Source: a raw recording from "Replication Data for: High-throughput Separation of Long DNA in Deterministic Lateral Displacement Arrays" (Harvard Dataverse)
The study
The authors push stained, purified DNA by pressure through PDMS micropillar arrays (deterministic lateral displacement) and record where DNA of different lengths lies across the array. There are no cells or enzymes. The collection covers different pressures, DNA concentrations, lengths and devices.

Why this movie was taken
It is one pressure (2000 mbar, about 15 mm/s mean speed in the gaps) in a series with phage lambda DNA (48.5 kbp, 230 µg/mL) mixed with a 0.25-10 kbp ladder (100 µg/mL), in 1x TE with Pluronic. The sample enters along one side, beside DNA-free buffer; this view is the outlet region. Two panels show the same region simultaneously, not registered: left lambda (YOYO-1), right ladder (YOYO-3); sides and dyes are inferred and bleed-through is uncorrected. Pillars are unstained (pitch about 18 µm, gaps 2.8 µm). Flow is right to left (inferred). Widefield, 10x, 1.6 µm/pixel; 220 consecutive frames 51.7 ms apart, 50 ms exposure, from 4.29 to 15.63 s of a 20 s recording. DNA moves hundreds of µm per exposure, so single molecules are blurred and pattern motion may be aliased. Fixed contrast per panel; brightness is not comparable between panels.

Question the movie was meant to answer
How are the long and short DNA distributed across the array outlet at this pressure and concentration, and is the distribution steady over time?

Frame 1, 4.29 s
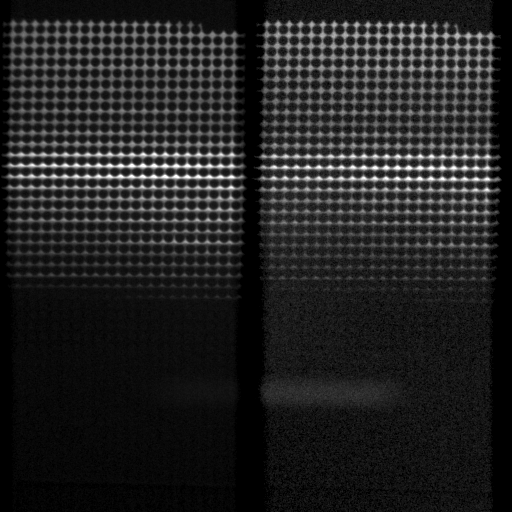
The system is a purified polymer solution driven through a sieve: long lambda DNA and a 0.25-10 kbp ladder flow between PDMS posts, with no cells or enzymes. In deterministic lateral displacement, small molecules stay on average with the fluid, while effectively larger ones are bumped by successive posts along the tilted array and cross into buffer. Lambda DNA is a soft coil that fast flow can stretch. At 230 µg/mL its coils probably overlap (400 µg/mL is about four times the overlap concentration, PMC10893274), so long and short molecules may not move independently. The experiment asks where each population exits at 2000 mbar, and whether that holds steady.

Here flow is already established, and much of the DNA lies away from the upper wall, probably the sample side. DNA fills the spaces between posts fairly evenly there, peaks in three or four lanes about a third of the way across the array, then tails off through about ten more, leaving the far side essentially DNA-free. In the bright lanes DNA forms streams with cusps on one side, consistent with displaced molecules riding along the posts, though one frame cannot show their paths. Some tail lanes are brighter upstream, so the tail may fluctuate.

The ladder panel repeats the lambda peak and tail, which bleed-through or ladder carried along with lambda could both explain. Beside the upper wall, however, the ladder signal is about one and a half times stronger relative to lambda than at the peak, so some short DNA probably stays near the sample side.

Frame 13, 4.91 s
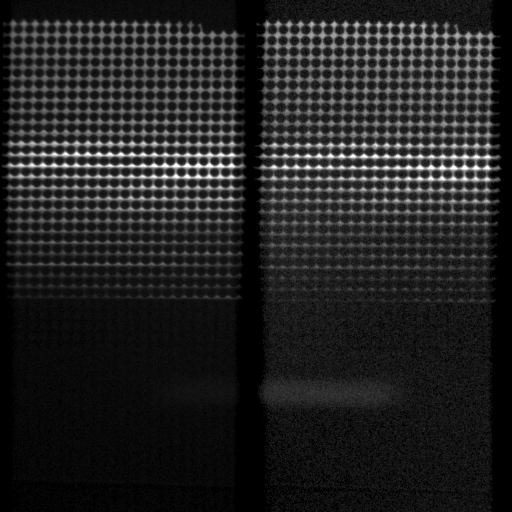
The outlet distribution keeps its overall form but is not steady in detail. DNA near the upper wall stays evenly spread, while the peak shifts by only about half a lane toward that wall, with some back-and-forth, and the tail lanes strengthen and fade between views about 0.1 s apart. By the end, DNA fills the outermost tail lane more completely, so the profile is being redistributed rather than simply retreating.

Fluid should cross this field in less than a tenth of a second, because it slows between the gaps, so these changes mostly reflect successive DNA arriving in different lanes. Late on, DNA in the lower peak lanes also brightens between posts at the upstream end, in compact patches a few posts long. In other post arrays, dense DNA collects in the stagnant pockets between successive posts and is shed again in cycles (PMC10893274), which is probably what these patches show.

Inertia is negligible in gaps this small; stretched, overlapping lambda coils probably generate elastic stresses that destabilize the flow. Variable supply or transient clogging upstream remains possible. The ladder signal follows the same changes, consistent with shared transport or bleed-through.

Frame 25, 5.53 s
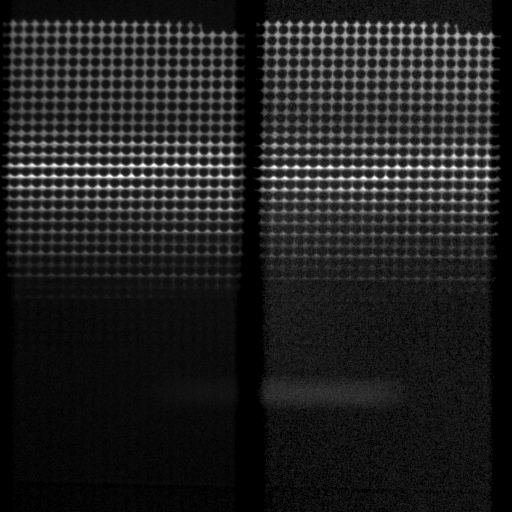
The DNA distribution reverses its earlier drift. The peak moves about half a lane back toward the buffer side after its innermost position near 5.1 s, so it is wandering around a preferred position. Lambda first peaks in the upper bright lanes, then from about 5.2 s the next lanes out take over while the innermost bright lane dims. The tail changes differently: DNA reaches one lane farther out near 5.1 s, then largely leaves the outermost lanes, so the displaced band ends narrower.

A different motion runs through the peak. From 4.91 to 5.17 s DNA gathered between posts passes downstream as a compact patch, only about two posts per 0.05 s (roughly 0.7 mm/s), with the patch in the next row toward the buffer a few posts ahead. DNA is probably piling up in the pockets between posts and being handed on, as in elastic DNA waves known from other arrays (PMC10603618), because material moving with the streams would smear out within one exposure.

Tail DNA also becomes uneven, with stronger lanes separated by weak ones that change from view to view. DNA probably arrives in discrete streams that switch lanes upstream, as elastic instability could cause. DNA near the upper wall hardly changes, arguing against a simple change in overall supply, though local upstream clogging remains possible. The ladder panel repeats the peak shift and tail loss.

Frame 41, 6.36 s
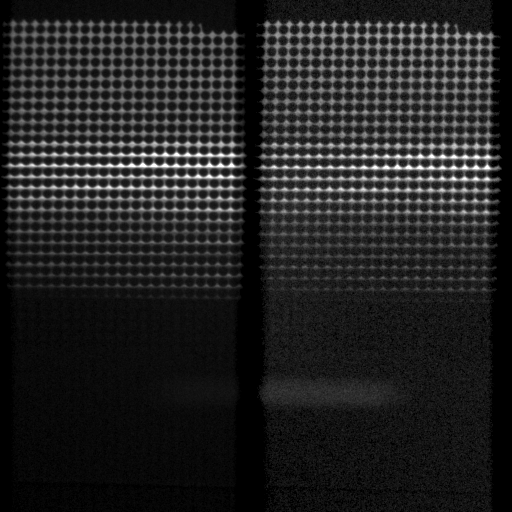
The displaced DNA spreads over more lanes again, but its peak and its edge do not move together. The centre of the peak stays within a fraction of a lane throughout; near the end its innermost bright lane strengthens, so the peak broadens toward the upper wall rather than shifting. Meanwhile the tail is cut back and refilled: it weakens at about 5.8 s, recovers, ends abruptly a few lanes short at 6.21 s, then by 6.36 s reaches slightly beyond its 5.53 s limit as a weak, fairly even plateau. The whole band has therefore not simply slid sideways.

The innermost peak lanes end brightest upstream. One exposure lasts about as long as the streams need to cross the view, so this probably marks a stream that arrived late in the exposure, although DNA crossing lanes within the view would look similar. Either fits fluctuating elastic stress; intermittent upstream clogging is less likely to make the tail recover repeatedly, but is not excluded.

DNA near the upper wall stays nearly constant, and the ladder signal follows lambda.

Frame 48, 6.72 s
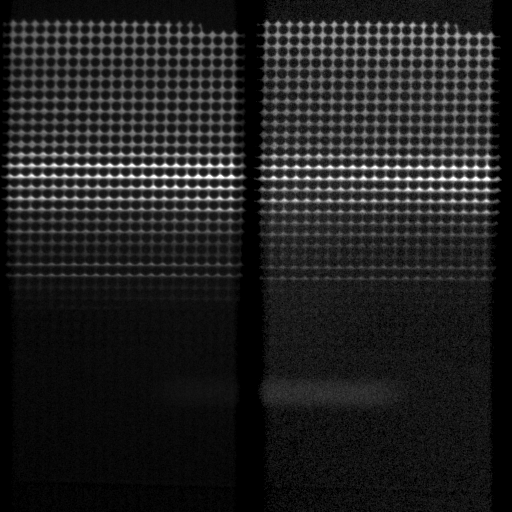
The lambda peak moves back about half a lane toward the buffer side, continuing its wandering around a preferred position: the innermost bright lane first brightens, stays strong to 6.57 s, then dims by 6.72 s, while lanes farther out strengthen. DNA near the upper wall scarcely changes, so supply on that side looks steady.

The tail is more restless. Its outermost lanes fade by 6.46 s, a few return as separate streams by 6.57 s, and at 6.62 s the tail ends sharply at one strong lane. At 6.67 s two lanes farther out brighten only upstream, and by 6.72 s they glow along the whole view, beyond a gap of dim lanes. DNA evidently arrives there as discrete streams from upstream, supporting the inferred flow direction and upstream lane switching, probably by elastic instability; intermittent clogging remains possible.

The ladder panel repeats these changes lane by lane, as expected for shared transport or bleed-through.

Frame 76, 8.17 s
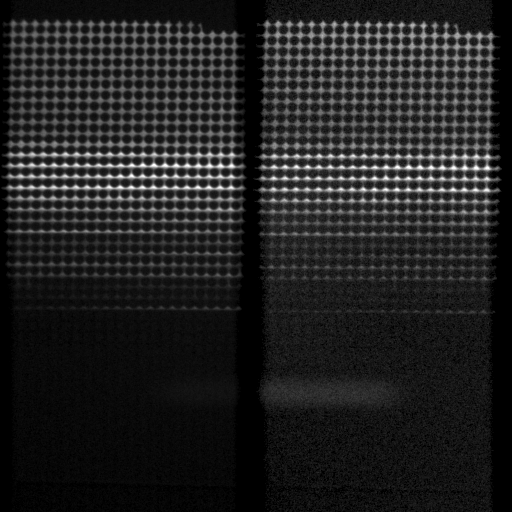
The lambda DNA keeps switching between wide and narrow spreads. After 6.72 s its peak moves outward, reaching about half a lane farther by 6.98 s and then sharing its DNA among more lanes, while the displaced edge advances about two lanes toward the buffer. DNA has largely left those outer lanes by 7.71 s, and the tail ends sharply again at 7.91 s. By 8.17 s a separate stream lies three lanes beyond that edge, past nearly dark lanes and brighter upstream, so it may have arrived during the exposure. The strongest inner-tail lane also changes position repeatedly. Meanwhile the peak leans back toward the upper wall from about 7.7 s, then flattens across four comparable lanes.

In a tilted array, a molecule that keeps being bumped stays in one lane, while one that slips between posts falls back. An outlet lane therefore probably reflects how much of its journey a molecule spent bumped. Elastic stress could make whole groups of molecules switch together, producing these isolated streams; clogging remains possible. The ladder signal shows the same far stream.

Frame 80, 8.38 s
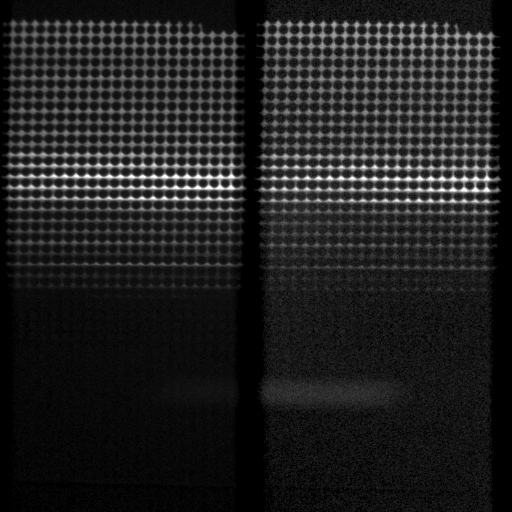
The lambda DNA gathers into a tighter band, with its peak and far edge moving in opposite directions. The four comparable peak lanes give way to the outer ones: the inner lanes dim, most clearly at 8.33 s, and by 8.38 s the brightest lane lies one farther toward the buffer, strongest upstream. Meanwhile the isolated far stream is weaker at 8.23 s and gone by 8.28 s. It behaves like a short-lived pulse, probably about 0.1 s long, rather than a stable displaced fraction. DNA then refills nearer tail lanes, and the tail ends about two lanes short of the lost stream.

A uniform sideways shift of the flow would not move peak and edge oppositely. More probably, elastic stress upstream keeps changing how long groups of molecules stay bumped; a transient clog is less simple but possible. DNA near the upper wall stays steady. The ladder signal shows the same lost stream and peak shift.

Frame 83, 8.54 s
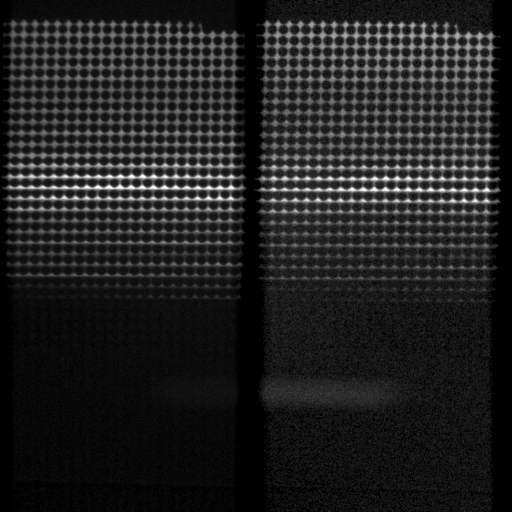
The lambda DNA extends outward again. The two strongest lanes stay in place but the outer one becomes the brighter, the inner shoulder dims and the next lanes toward the buffer hold or strengthen, so the profile leans outward by a fraction of a lane. The outer tail first weakens at 8.43 s, strengthens mainly upstream at 8.48 s, and by 8.54 s its lanes glow along the view, with faint DNA one lane beyond the former edge. This refilling again points to newly arriving groups of molecules that stayed bumped longer upstream.

Within the peak, DNA also brightens between posts in compact patches: one lies at the upstream end at 8.38 s, a few posts downstream at 8.43 s and near the middle by 8.48-8.54 s, while new patches appear behind it. It advances only a few posts per exposure, several times slower than the streams beside it, which cross most of the view in that time. DNA is therefore probably accumulating in the pockets between posts and being passed on as a slow elastic wave. The wall-side DNA stays nearly steady, and the ladder signal follows lambda.

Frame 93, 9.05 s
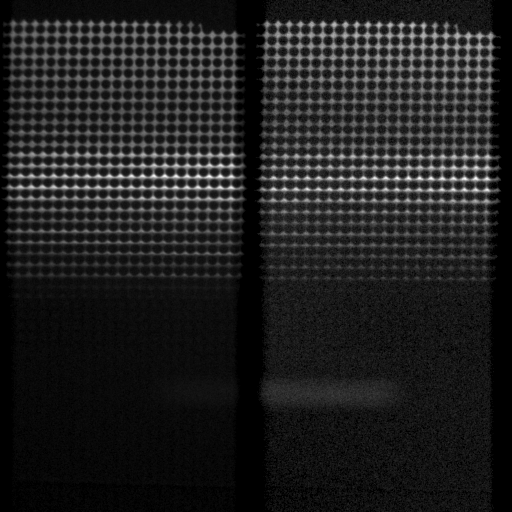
The lambda DNA first splits at its displaced edge while its peak reaches its farthest position yet, near 8.74 s, then the whole distribution retreats toward the upper wall. By 8.64 s DNA has largely left the middle tail lanes, but the two farthest lanes still carry it and the outermost is a little stronger. This leaves a far stream beyond a dim gap that lasts through 8.69 s and is gone by 8.79 s, when the tail ends sharply two lanes closer in. A weak return one lane farther out around 8.85-8.95 s fades as another isolated stream, weaker and mainly upstream, lights the 8.69 s lane at 9.00 s and is gone by 9.05 s.

Far streams like those at 6.72 and 8.17 s therefore recur. The 8.64 s stream became isolated as its neighbours emptied, not by arriving alone. Recurrence fits repeated elastic switching upstream better than a single clog, though intermittent clogging could also do it.

From 8.95 s the inner shoulder strengthens, and by 9.05 s the peak lies more than half a lane nearer the wall, while its outer lane dims. Peak and edge now retreat together, so they are neither locked together nor always opposed. Wall-side DNA stays steady; the ladder signal follows lambda.

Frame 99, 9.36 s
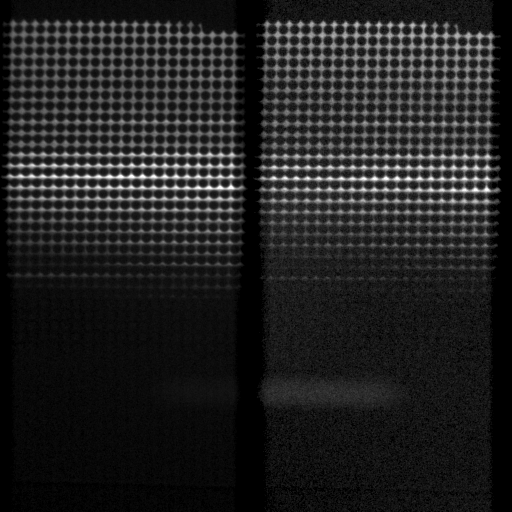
The lambda DNA keeps its edge near the same place, but redistributes behind it. The strongest outer-tail stream steps outward one lane by 9.16 s; at 9.21 s it shares the tail with its inner neighbour while the edge stream beyond it is weaker. At 9.26 s the inner of these streams dominates and the lane before the edge goes dim. By 9.31 s most of the outer tail has emptied except for the edge stream. At 9.36 s DNA refills it from upstream, with faint signal one lane farther out.

The peak stays around the same few lanes, but its innermost lane dims near 9.21 s and returns by 9.36 s, when the brightest lane lies one farther toward the buffer upstream than downstream. This fits newly arriving DNA that stayed bumped longer.

A steady edge can therefore hide rapid exchange of streams, probably through elastic switching upstream, although clogging is not excluded. Wall-side DNA hardly changes, and the ladder signal follows lambda.

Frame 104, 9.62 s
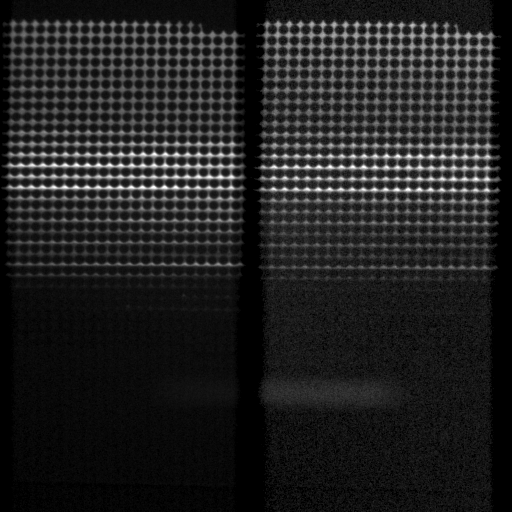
The lambda DNA pulls its peak back toward the upper wall while its displaced edge first fills, then thins. By 9.42 s the tail that was filling from upstream carries DNA along the whole view, as expected for a group of molecules arriving with the flow. The edge stream, one lane beyond its main 9.36 s position, strengthens to a sharp limit at 9.52 s, fades by 9.57 s and is nearly gone by 9.62 s. A stream two lanes closer in then dominates the outer tail, while faint DNA appears upstream about two lanes beyond the lost edge, perhaps the start of another excursion.

The peak stays put until about 9.57 s, with bright patches between posts upstream. By 9.62 s its inner lanes strengthen and the lane just outside dims, giving four bright lanes with an abrupt outer shoulder. Such separate timing again suggests local lane switching upstream, probably elastic, though intermittent clogging remains possible. Wall-side DNA stays steady, and the ladder signal follows lambda.

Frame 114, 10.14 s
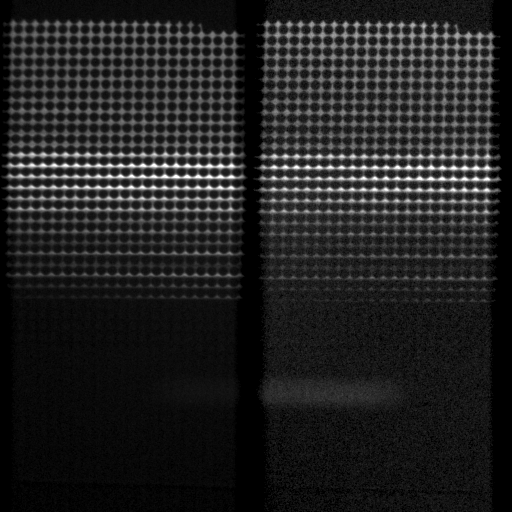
The lambda DNA empties its outer tail, then rebuilds a broader displaced band while its peak spreads outward. By 9.73 s the stream that dominated the outer tail has largely gone. The faint DNA beyond the old edge has become a weak far band by 9.78 s, mostly upstream, so that excursion carried little material.

At 9.88 s DNA returns as separate tail streams. At 9.99 s one is brighter downstream while DNA farther out is brighter upstream, as if one group is leaving as another arrives, which supports the inferred flow direction. By 10.04 s the tail ends sharply, and by 10.14 s it extends about one lane farther.

Meanwhile the lanes just outside the peak strengthen from 9.88 s, replacing the abrupt shoulder with about six bright lanes, and the peak's centre moves about half a lane toward the buffer. Compact patches recur between posts from 9.88 to 10.04 s. More molecules are probably staying bumped longer as elastic stress fluctuates upstream, though intermittent clogging remains possible. Wall-side DNA stays steady, and the ladder signal follows lambda.

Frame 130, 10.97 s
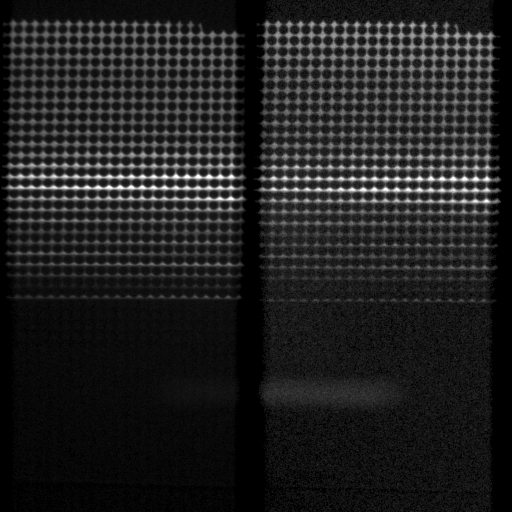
The lambda DNA concentrates farther from the upper wall while its displaced edge retreats and returns twice. The six bright lanes at 10.14 s narrow as the innermost fades, mostly by 10.30 s. It recovers only briefly at 10.50 s, and by 10.97 s the peak's centre lies about half a lane and its brightest lane one lane toward the buffer, with its outer lane brightest upstream. This fits newly arriving DNA that stayed bumped longer.

The edge pulls in about one lane by 10.30-10.40 s, returns by 10.56 s as a more evenly filled tail, then retreats two lanes by 10.71 s. Faint DNA reappears beyond it at 10.76 s, and by 10.97 s a stream again marks the 10.14 s limit, past a dim lane. Meanwhile one strong mid-tail stream keeps the same lane from 10.71 to 10.87 s, longer than most, before DNA spreads evenly through the next lanes out by 10.97 s.

Repeated recovery to the same lane favours fluctuating elastic stress over a lasting clog, though intermittent clogging remains possible. Wall-side DNA stays nearly steady; the ladder signal follows lambda.

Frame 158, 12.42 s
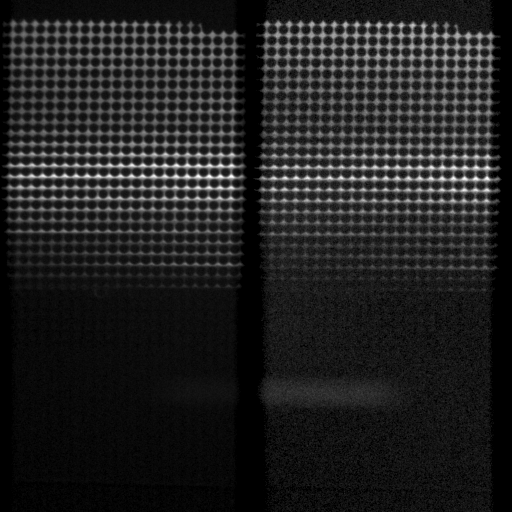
The lambda DNA moves its peak back toward the upper wall, while its displaced edge retreats, recovers and retreats slightly again. The peak keeps its outward position, with some flattening at 11.23 s, until about 11.95 s. By 12.16 s it lies about one lane nearer the wall, and at 12.42 s it is broader and weaker. The edge pulls in two lanes by 11.23 s, and DNA returns as a separate stream at its 10.97 s limit by 11.95 s.

At 12.16 s the edge stream lies one lane farther out upstream than downstream, as if a more displaced group is replacing an earlier one, though lane crossing within the view is possible. At 12.21 s a very faint stream runs three lanes beyond the edge and is gone in the next view. At 12.42 s mid-tail DNA is brightest upstream, another apparent arrival. Elastic lane switching probably continues upstream.

Small bright spots between tail posts at 11.95 and 12.16 s may be passing clumps. At 12.37 s DNA beyond the edge lights only a few posts, and an arc hugs one of the same posts at 12.42 s, so a molecule or bundle was probably snagged there for about 0.05 s. Local snagging may therefore contribute. Wall-side DNA stays steady; the ladder signal follows lambda.

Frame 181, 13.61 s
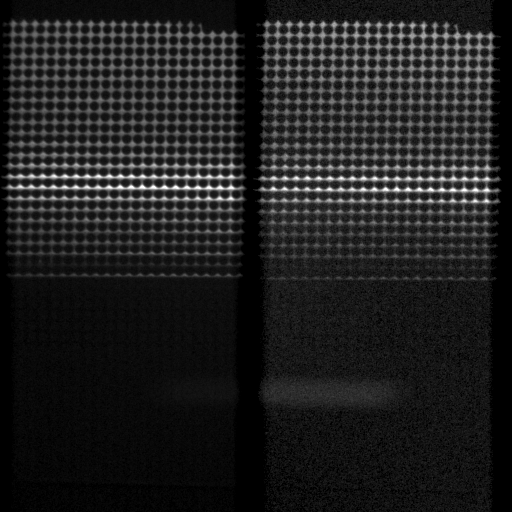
The lambda DNA first spreads back toward the upper wall, then gathers into a narrower peak farther out. Its inner shoulder strengthens from 12.83 s and the brightest lane lies one nearer the wall at 12.99 s, though the peak's centre barely moves, just as two streams of similar strength mark the far edge. By 13.40 s the inner lanes dim and at 13.61 s three strong lanes remain along the whole view, with the centre more than half a lane farther out than at 12.99 s. Molecules arriving late had probably stayed bumped longer on average.

The tail again changes separately. It ends sharply at 12.63 s, reaches faintly two lanes farther at 12.83 s, and has largely lost its outer lanes by 13.35 s. In that emptied region an isolated stream enters from upstream at 13.30 s, lights its lane along the whole view at 13.35 s, four lanes beyond the main edge, and has all but gone at 13.40 s. Such a brief pulse shows a group of molecules passing together on a much more displaced path. At 13.61 s a thin, cusped stream returns at the 12.63 s limit, past a dim lane. Reuse of the same lane favours recurring elastic switching upstream, though intermittent clogging remains possible. Wall-side DNA stays nearly steady, and the ladder signal follows lambda.

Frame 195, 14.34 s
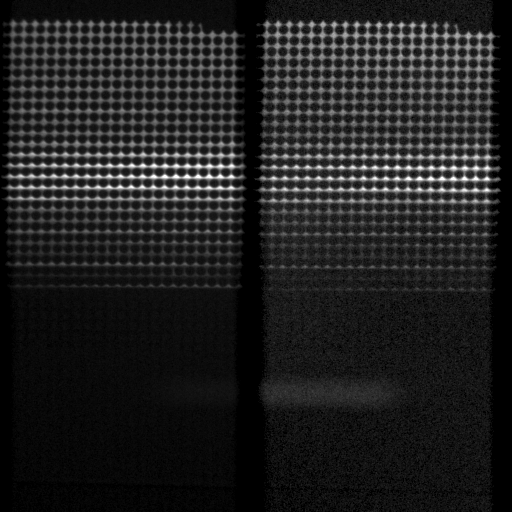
The lambda DNA broadens in both directions: its peak shifts toward the upper wall while its displaced edge reaches one lane farther into the buffer. The three peak lanes hold until 13.87 s, an inner lane joins by 13.97 s, and about five bright lanes are present by 14.34 s. At 14.23 s the newest DNA, upstream, is strongest in the outer peak lanes; 0.1 s later it is strongest about one lane nearer the wall, so successive groups had probably stayed bumped for different times.

The tail switches faster. The 13.61 s edge stream is nearly gone by 13.71 s, while faint DNA lies beyond it. A new edge forms one lane farther out from 13.97 s, is strongest at 14.02 s, fades, pulls in two lanes by 14.23 s, then returns to that lane at 14.34 s past a dim lane.

A uniform sideways flow shift would not broaden both sides. Elastic switching upstream remains likely, though intermittent clogging could contribute. Wall-side DNA stays nearly steady, and the ladder signal follows lambda.

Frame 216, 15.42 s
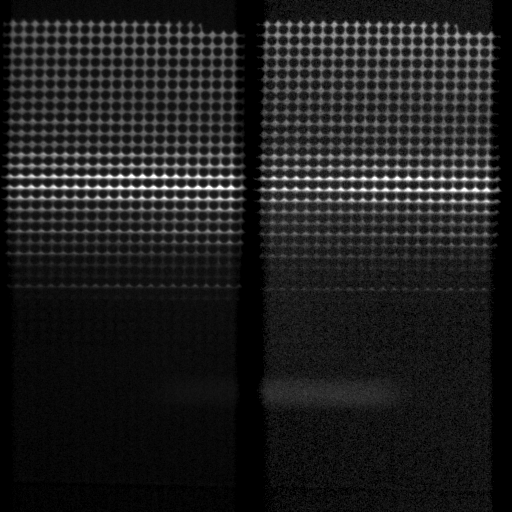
The lambda DNA pushes its displaced edge outward, loses it and refills it, while its peak broadens toward the upper wall and then tightens. By 14.70 s the edge stream lies one lane farther into the buffer, beyond a dim lane. At 14.85 s the edge is two lanes back and the mid-tail has thinned. DNA refills the tail by 15.27 s to its 14.34 s limit, but by 15.42 s only a weak stream remains there, past two dim lanes.

The inner peak lanes are strongest from 14.75 to about 15.0 s, then dim. Over the same interval compact patches of DNA between the peak posts enter upstream and work downstream a few posts per view, much slower than the streams, so the broadening coincides with another slow accumulation wave. By 15.42 s two lanes dominate, nearly one lane nearer the buffer, as though later molecules stayed bumped longer.

Near the recording's end, the distribution is confined but unsteady: DNA near the wall stays nearly constant, the peak wanders by about a lane, and the tail switches faster. Recurring elastic instability fits this best, although intermittent clogging remains possible. The ladder signal follows lambda, without excluding bleed-through.

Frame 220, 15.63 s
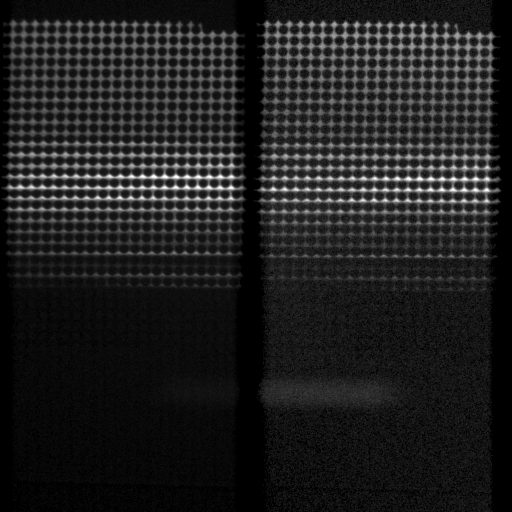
The lambda DNA shares its outer tail among different lanes once more, while its peak broadens on both sides. The edge stream fades by 15.47 s, returns at its old limit at 15.53 s, and by 15.58 s is weak and mainly upstream. The strongest outer-tail stream then moves one lane outward: that lane first brightens upstream at 15.58 s and fills along the view by 15.63 s, as DNA arriving from upstream would. Behind it the tail thins, and another stream appears one lane inside the old limit. Compact patches between the peak posts recur upstream at 15.53 s. By 15.63 s the inner shoulder and the lane just outside the peak are both stronger.

The recording therefore ends with a bounded but unsteady distribution: steady near the wall, a slightly wandering peak and a rapidly switching tail. Elastic instability remains the likeliest cause, though local snagging may contribute. The ladder signal follows lambda's changes to the end, yet it remains relatively stronger beside the wall, as at the start. Long and short DNA are therefore probably separated only partly, by an amount that uncorrected bleed-through hides.

